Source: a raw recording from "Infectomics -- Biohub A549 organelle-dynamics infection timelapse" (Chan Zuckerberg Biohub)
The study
A collection of live timelapses of A549 human lung adenocarcinoma cells carrying fluorescent organelle reporters, imaged in 3D on the Mantis label-free and light-sheet microscope, either uninfected or infected with Zika or dengue virus. With this marker there are 12 uninfected, 6 Zika and 12 dengue fields. Fields of one well can overlap, so they are not independent replicates.

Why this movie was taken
It is one of the Zika fields (MOI 5), not chosen for what it shows; it may be uneventful. Top panel: light-sheet fluorescence, green = G3BP1, a cytosolic protein that gathers in stress granules. A viral sensor (magenta) is listed, but this well shows only background there, so no channel reports which cells are infected. Bottom panel: label-free phase of the same field, one plane. There are 44 frames, 27.6 min apart, from 4 to 23.8 h after infection (taking the archive's time as that of the first frame); 0.183 µm per pixel. Fluorescence is a projection that may not span the cells' whole depth, shown with gamma 0.7 and fixed contrast; the brightest parts can saturate. Bleaching, drift and focus are not corrected.

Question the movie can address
Does the distribution of G3BP1, or the shape, number or behaviour of the cells, change over these hours in a Zika-exposed well, and if so when and in which cells?

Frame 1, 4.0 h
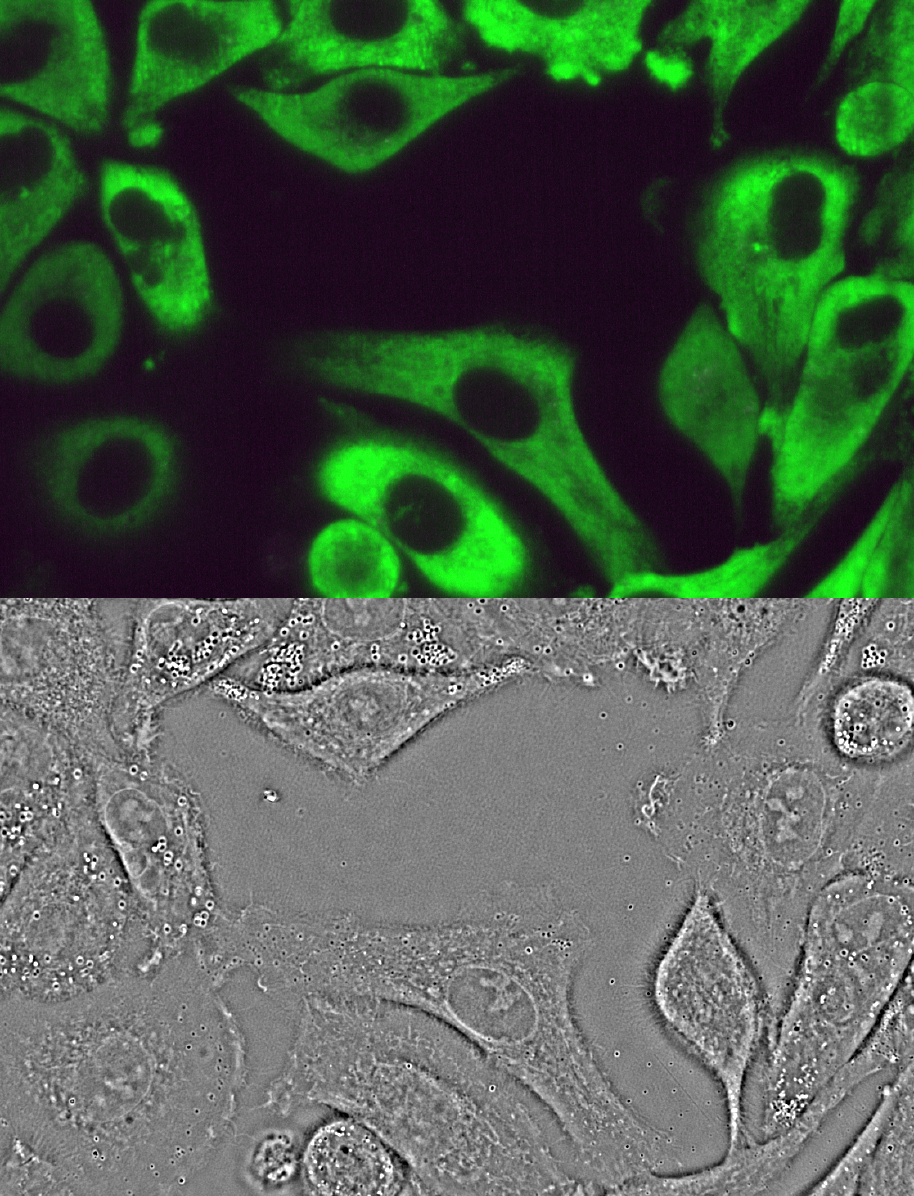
These A549 lung carcinoma cells carry G3BP1, an RNA-binding protein that normally stays dispersed in the cytosol. When stress kinases such as PKR phosphorylate eIF2α and translation stalls, G3BP1 binds the released mRNA and condenses with it into stress granules. Zika, whose RNA replicates on remodelled ER membranes, can provoke this response through double-stranded RNA. In other studies it also limits granule assembly and uses G3BP1 for its own replication, so infection need not produce granules. The movie asks whether G3BP1 or the cells change, without showing which cells are infected.

At 4 h, probably around viral entry and early translation, most cells look unstressed: G3BP1 fills the cytoplasm and is largely excluded from nuclei, whose nucleoli are clear in phase. Its level differs widely between neighbours, probably through uneven reporter expression. One spread cell bordering the gap has a small bright G3BP1 focus near its nucleus; a lone focus could be a granule or an aggregate. The cells form an incomplete layer around open substrate, most of them spread and attached. Two are rounded, with G3BP1 throughout, which could mean mitosis or detachment, and a spindle-shaped cell is thick and narrow. Refractile vesicles or lipid droplets crowd some cells. None of this can yet be attributed to Zika.

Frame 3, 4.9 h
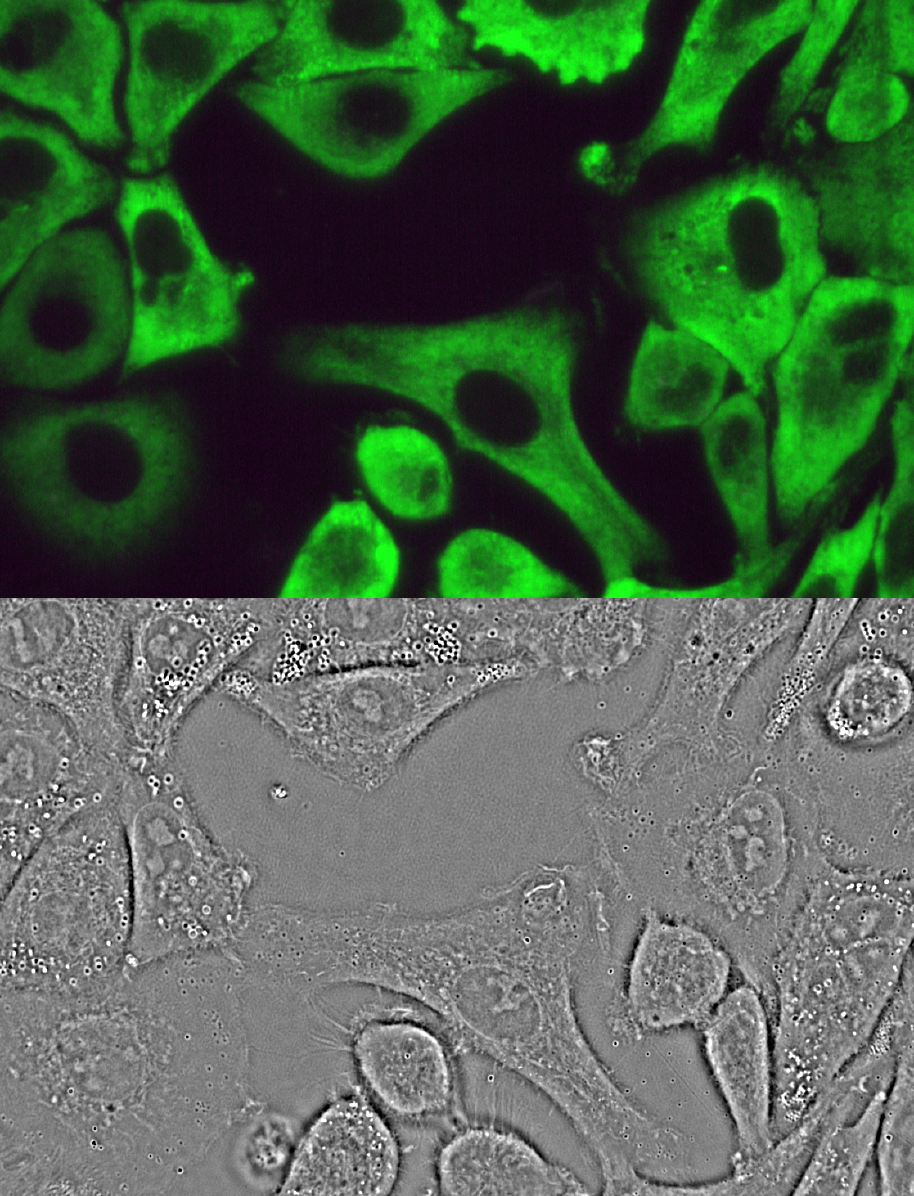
Two cells divide in under an hour, so at 4.9 h the cell cycle is still running in at least part of this Zika-exposed well. The spindle-shaped cell was already mitotic at 4 h, which explains its thickness and the G3BP1 spread throughout it. By 4.5 h it is two round daughters, and by 4.9 h these are re-attaching, with darker nuclear areas as rebuilt envelopes exclude G3BP1 again.

Its bright neighbour below the large spread cell goes from a flat cell with an intact nucleus to a rounded one, held by retraction fibres and with G3BP1 mixed through it after envelope breakdown. It is then replaced by two compact cells, almost certainly its daughters.

No cell assembles multiple granules. The lone focus persists in the spread cell bordering the gap, which now also holds G3BP1-free vacuoles. These may be macropinosomes, since its edge ruffled at 4.5 h. Nothing here separates infected from uninfected cells.

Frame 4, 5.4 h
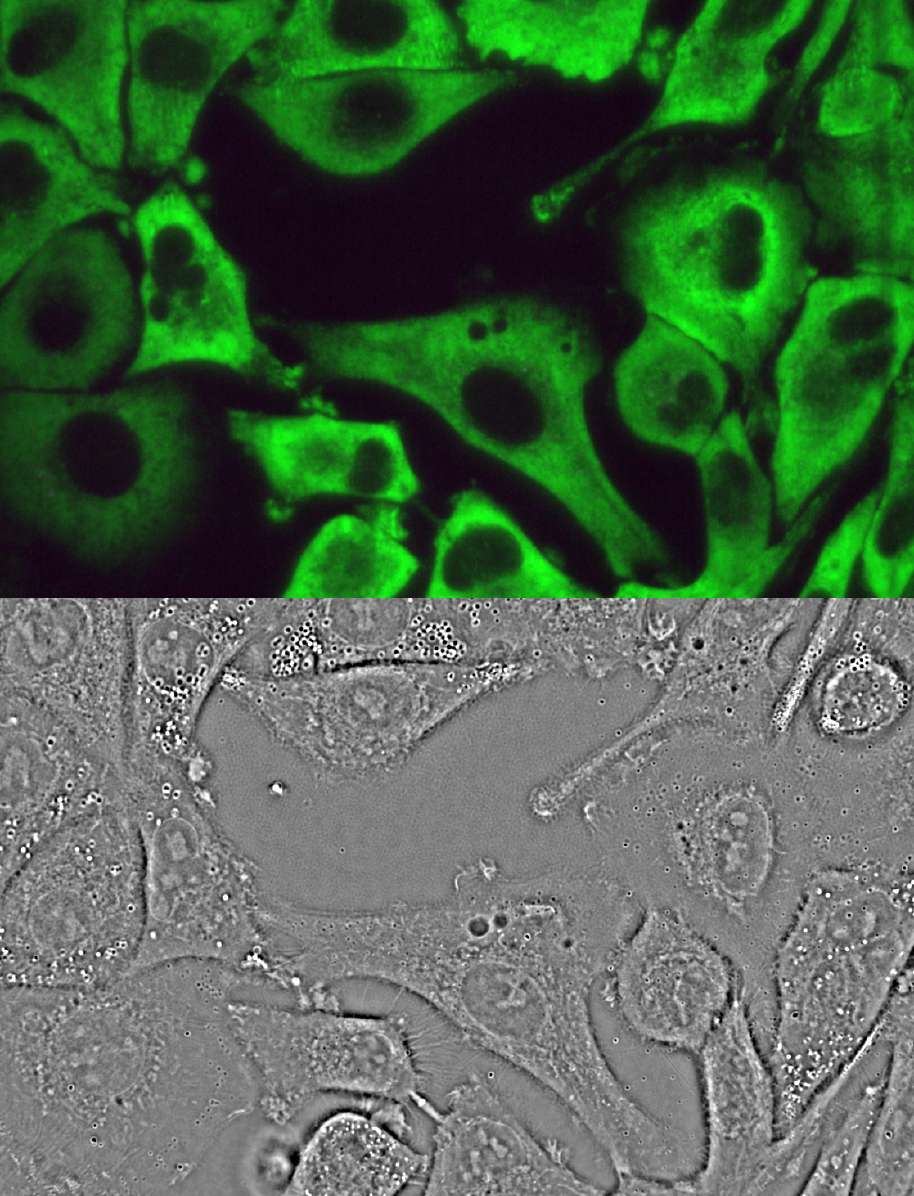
The newborn cells are finishing mitotic exit. The rounded bright daughters below the large spread cell re-attach: one becomes a polygon and the other flattens, and both regain sharp G3BP1-poor nuclei as nuclear exclusion is re-established. A thin strand joining them may be the remaining cytokinetic bridge, supporting their sister relationship. The adjacent cell stays compact and now has blebs or ruffles along its edge. The spindle-shaped cell's two daughters also flatten and show clearer nuclei.

The large spread cell gains several round, G3BP1-free vacuoles behind the edge that was ruffling at 4.9 h. They are probably macropinosomes, which form when ruffles close over fluid; uninfected A549 cells can do this too. Across the gap, another cell pushes a long, blunt-tipped process over open substrate.

In the cell with the lone focus, G3BP1 is brighter around the nucleus, probably because its centre has thickened, and most vacuoles are no longer evident. No cell shows a convincing set of stress granules, so these changes fit division and motility without requiring infection.

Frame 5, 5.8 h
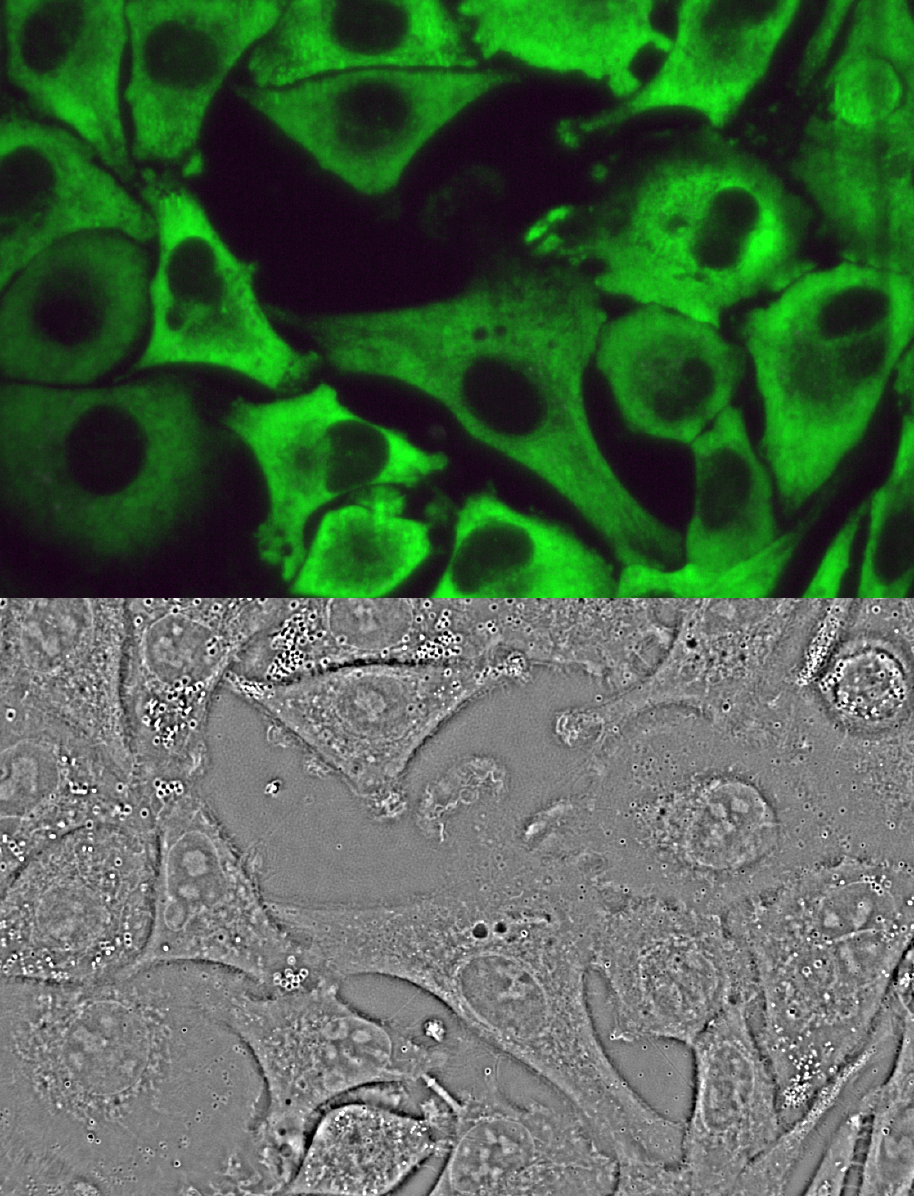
The cells bordering the gap are now remodelling their edges rather than mounting a visible stress response. The spread cell that held the lone focus pushes a thin lamella over the substrate. Bright, finger-like G3BP1 patches at its margin coincide with folds in phase, so they are probably thick cytoplasm in ruffles, not stress granules. No distinct focus stands out near its nucleus now, so the earlier one was transient or has left the imaged depth.

The large spread cell's vacuoles shrink and one almost disappears, as expected if macropinosomes lose fluid and membrane while maturing. A faint, ruffled arc farther into the gap is probably its advancing edge, too thin to hold much G3BP1. Meanwhile the neighbour's long process shortens, showing that its protrusion was exploratory.

The spindle-shaped cell's daughters keep spreading, as do both bright daughters, the polygonal one extending new protrusions. The compact cell between them is not a daughter: it is the round cell already present at 4 h, and it only ruffles along its edge. G3BP1 remains diffuse in the cytoplasm, with nothing distinguishing infected cells.

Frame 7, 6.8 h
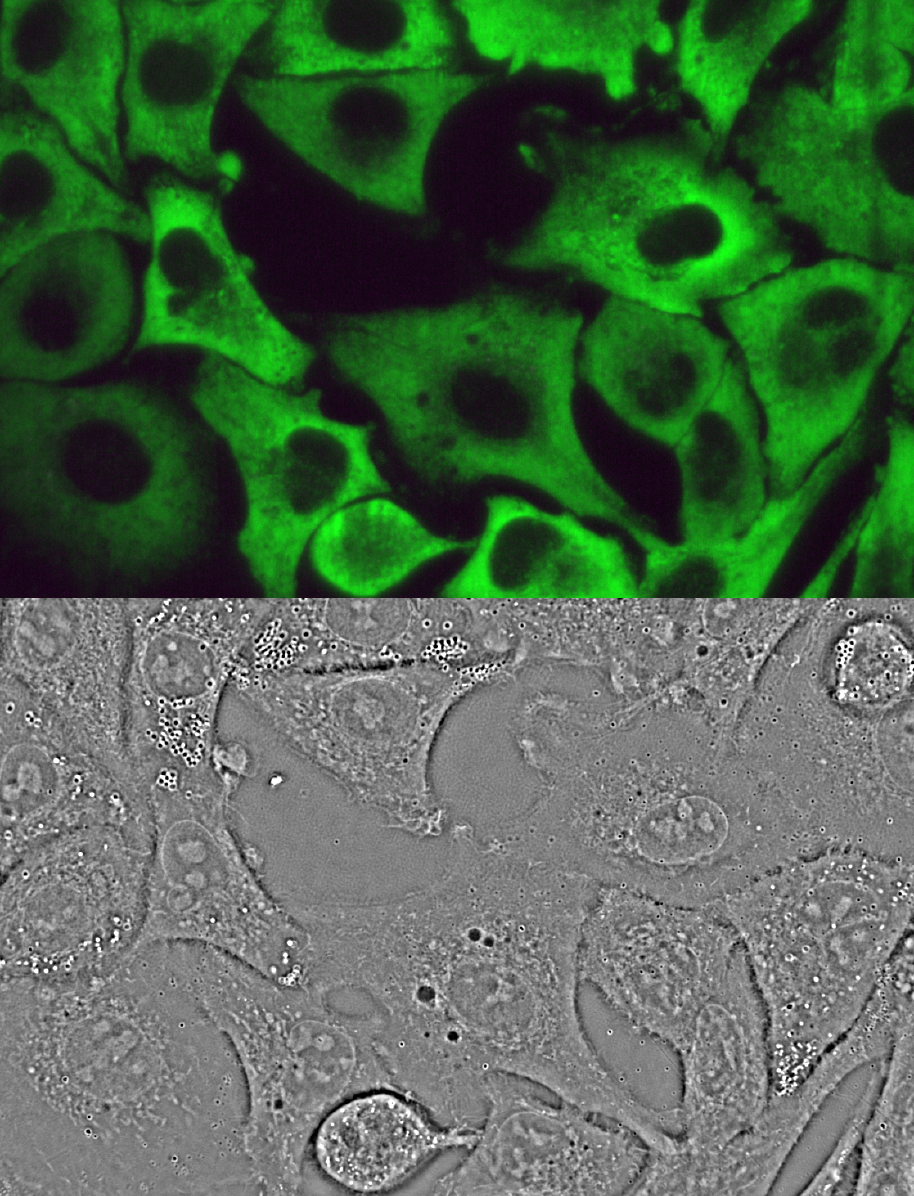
The large spread cell redirects its protrusive activity from the open gap to the cleft on its opposite side, where a lamella ruffles at 6.3 h and nearly fills the cleft by 6.8 h. New G3BP1-free vacuoles appear behind this edge. Their repeated link with ruffling strengthens the macropinosome explanation.

The neighbour that held the lone focus sends out a pointed, ruffle-tipped process, then shortens it as a thin lamella advances alongside. A tiny G3BP1 focus appears near its nucleus at 6.3 h, with fainter specks at 6.8 h. The earlier focus may therefore have recurred or merely moved in depth, but these specks do not make a convincing stress-granule response.

The compact cell, round since 4 h, becomes a teardrop tethered to one of the bright daughters, while both daughters stay spread. It has not divided, and its dimmer centre suggests an intact nucleus under thick cytoplasm, so it is probably attaching poorly rather than in mitosis; death is not evident. Its G3BP1 stays diffuse, and infection cannot be inferred.

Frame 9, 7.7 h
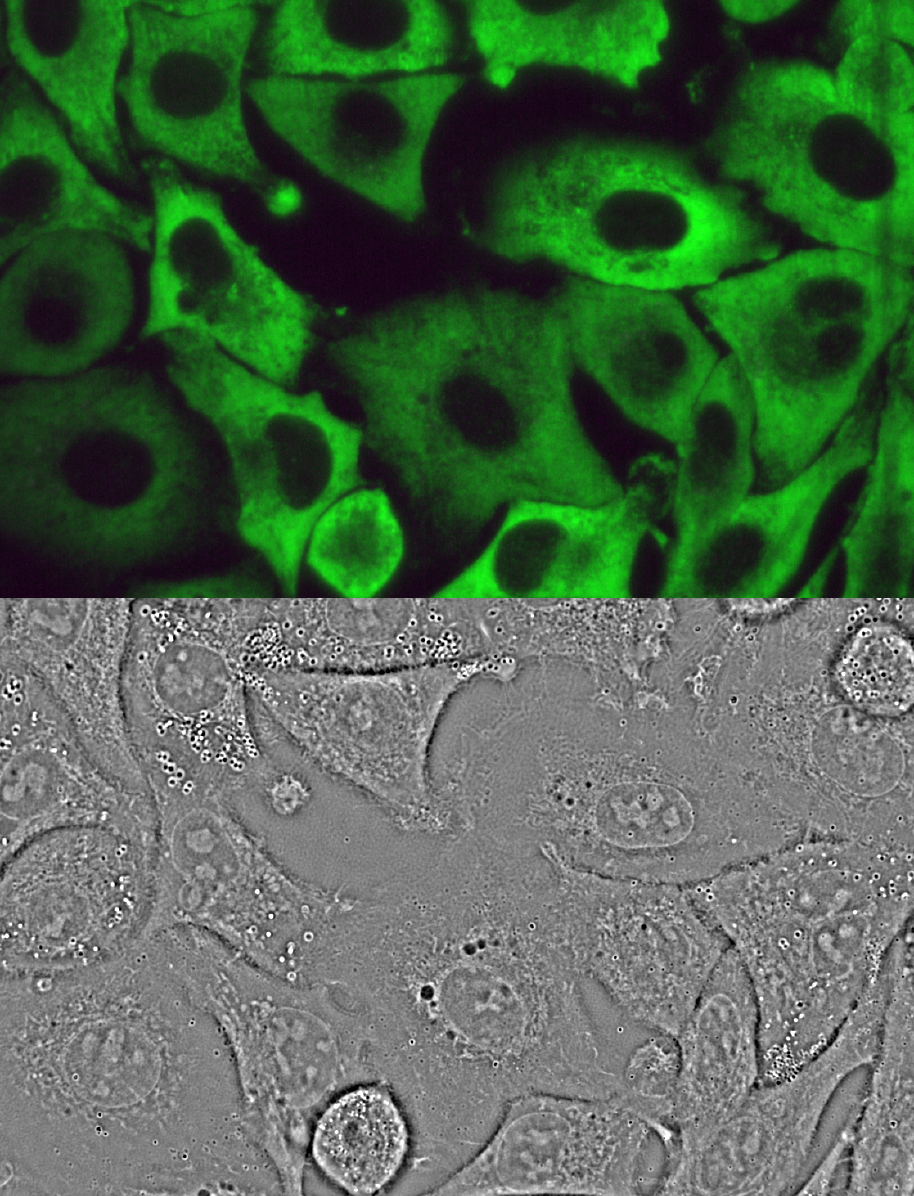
Two cells give up much of their substrate attachment in under an hour, while their neighbours keep spreading. At the upper margin, a bright elongated cell retracts at 7.2 h into a narrow tail trailing fine retraction fibres. By 7.7 h only a rounded edge remains in view, so it could be contracting or entering mitosis. The teardrop-shaped compact cell loses its tether and becomes round again, as it was at 4 h, with no fragmentation to indicate death.

The cell that held the lone focus shows several G3BP1 specks beside its nucleus at 7.2 h, but they are much less distinct by 7.7 h. Such short-lived specks could be small granules or uneven cytoplasm, not a sustained stress response. It also withdraws its ruffled process.

The large spread cell widens into the cleft, where a crown-like ruffle appears at the far end, apparently from the flatter of the two bright daughters. The spread cell's remaining vacuoles now sit close to its nucleus, consistent with macropinosomes moving inward as they mature. None of this identifies infected cells.

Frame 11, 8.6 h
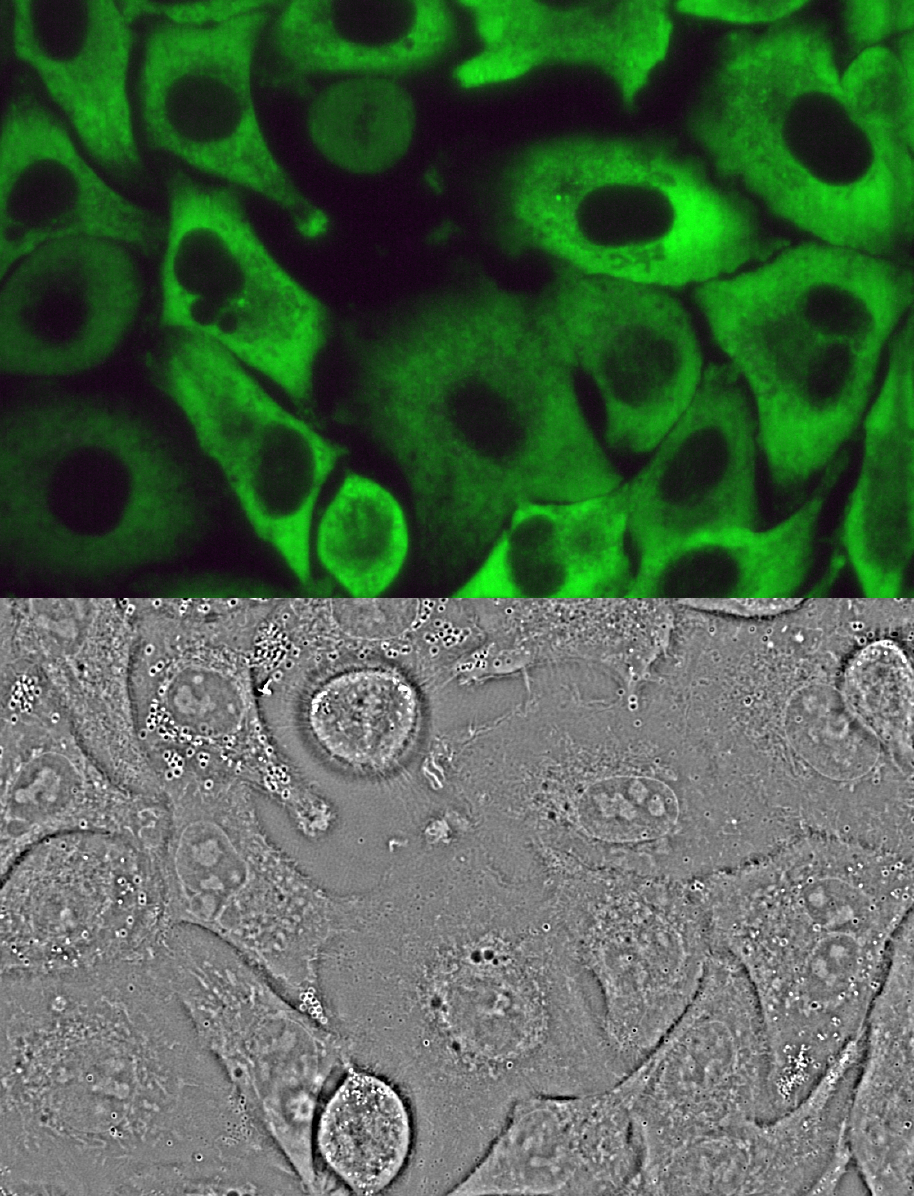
Another cell enters mitosis, so at 8.6 h this well is still cycling. The triangular cell at the upper edge of the gap keeps its G3BP1-poor nucleus at 8.1 h, although its darker phase margins suggest it is already thickening. By 8.6 h it is a sphere ringed by fine retraction fibres. G3BP1 fills it after envelope breakdown except for a faint central band, probably chromosomes aligning at metaphase.

The flatter bright daughter turns its ruffling edge into a broad process along the cleft by 8.1 h, supporting it as the source of that ruffle, then withdraws by 8.6 h as the slender neighbour widens and the cleft narrows. The compact round cell beside it regains a pointed attachment, arguing against progressive detachment.

The lone-focus cell still has one or two specks beside its nucleus. They have persisted or recurred without multiplying, and no cell shows a convincing stress-granule response.

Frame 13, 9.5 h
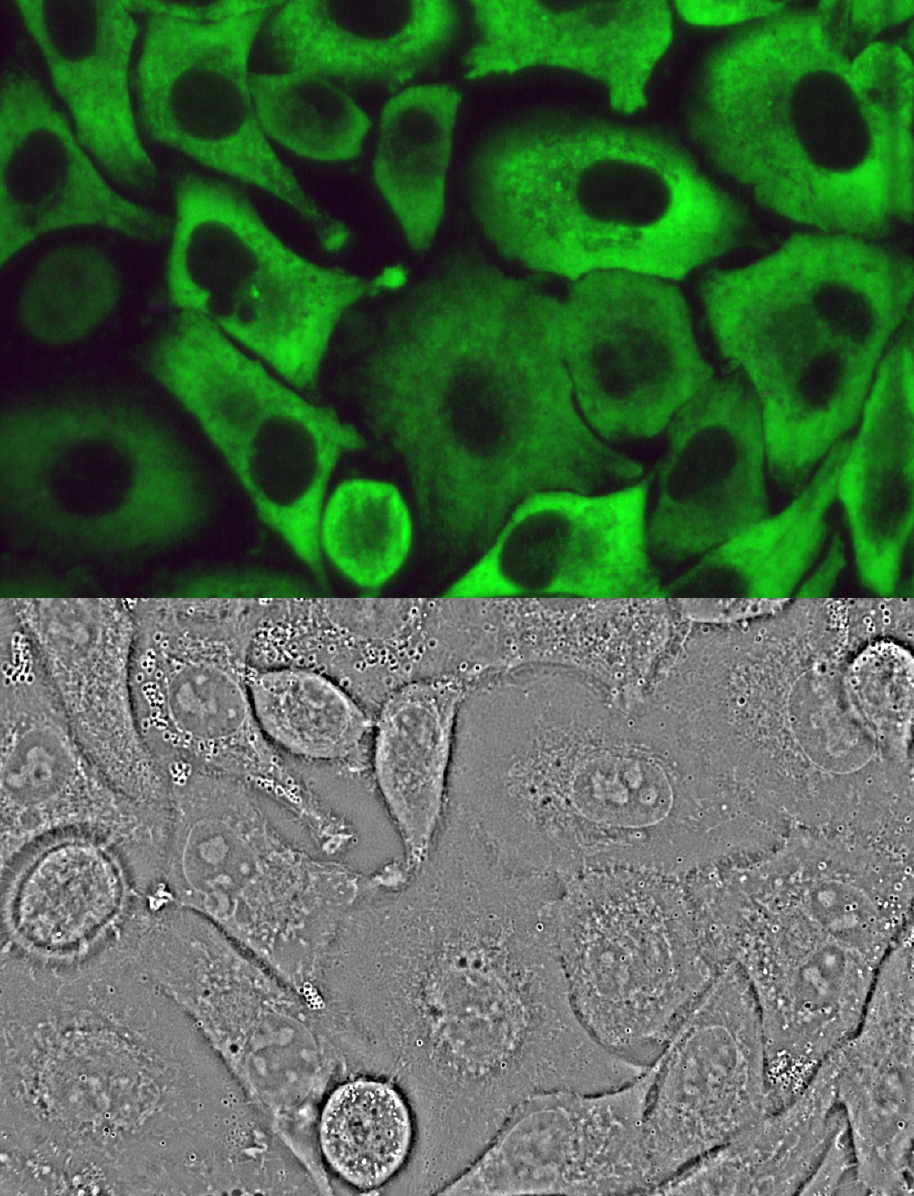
The metaphase cell completes division and another cell enters mitosis, so this exposed well is still cycling at 9.5 h. The sphere has become two daughters by 9.1 h, each already regaining a G3BP1-poor nucleus. By 9.5 h they have elongated, one reaching into the gap, and a small refractile point where they meet may be the midbody. At the left margin, a dim, flat cell keeps its nucleus at 9.1 h, then by 9.5 h is a sphere ringed by retraction fibres with G3BP1 throughout, as expected after envelope breakdown.

The compact cell loses its pointed attachment and is round again, so its recovery was brief; its membrane remains intact, without signs of death.

The lone-focus cell spreads farther into the gap while its specks fade. The cell with the lobed nucleus extends a bright-tipped process and shows one or two tiny perinuclear foci from 9.1 h. These could be small granules or aggregates, but there is no widespread stress-granule response.

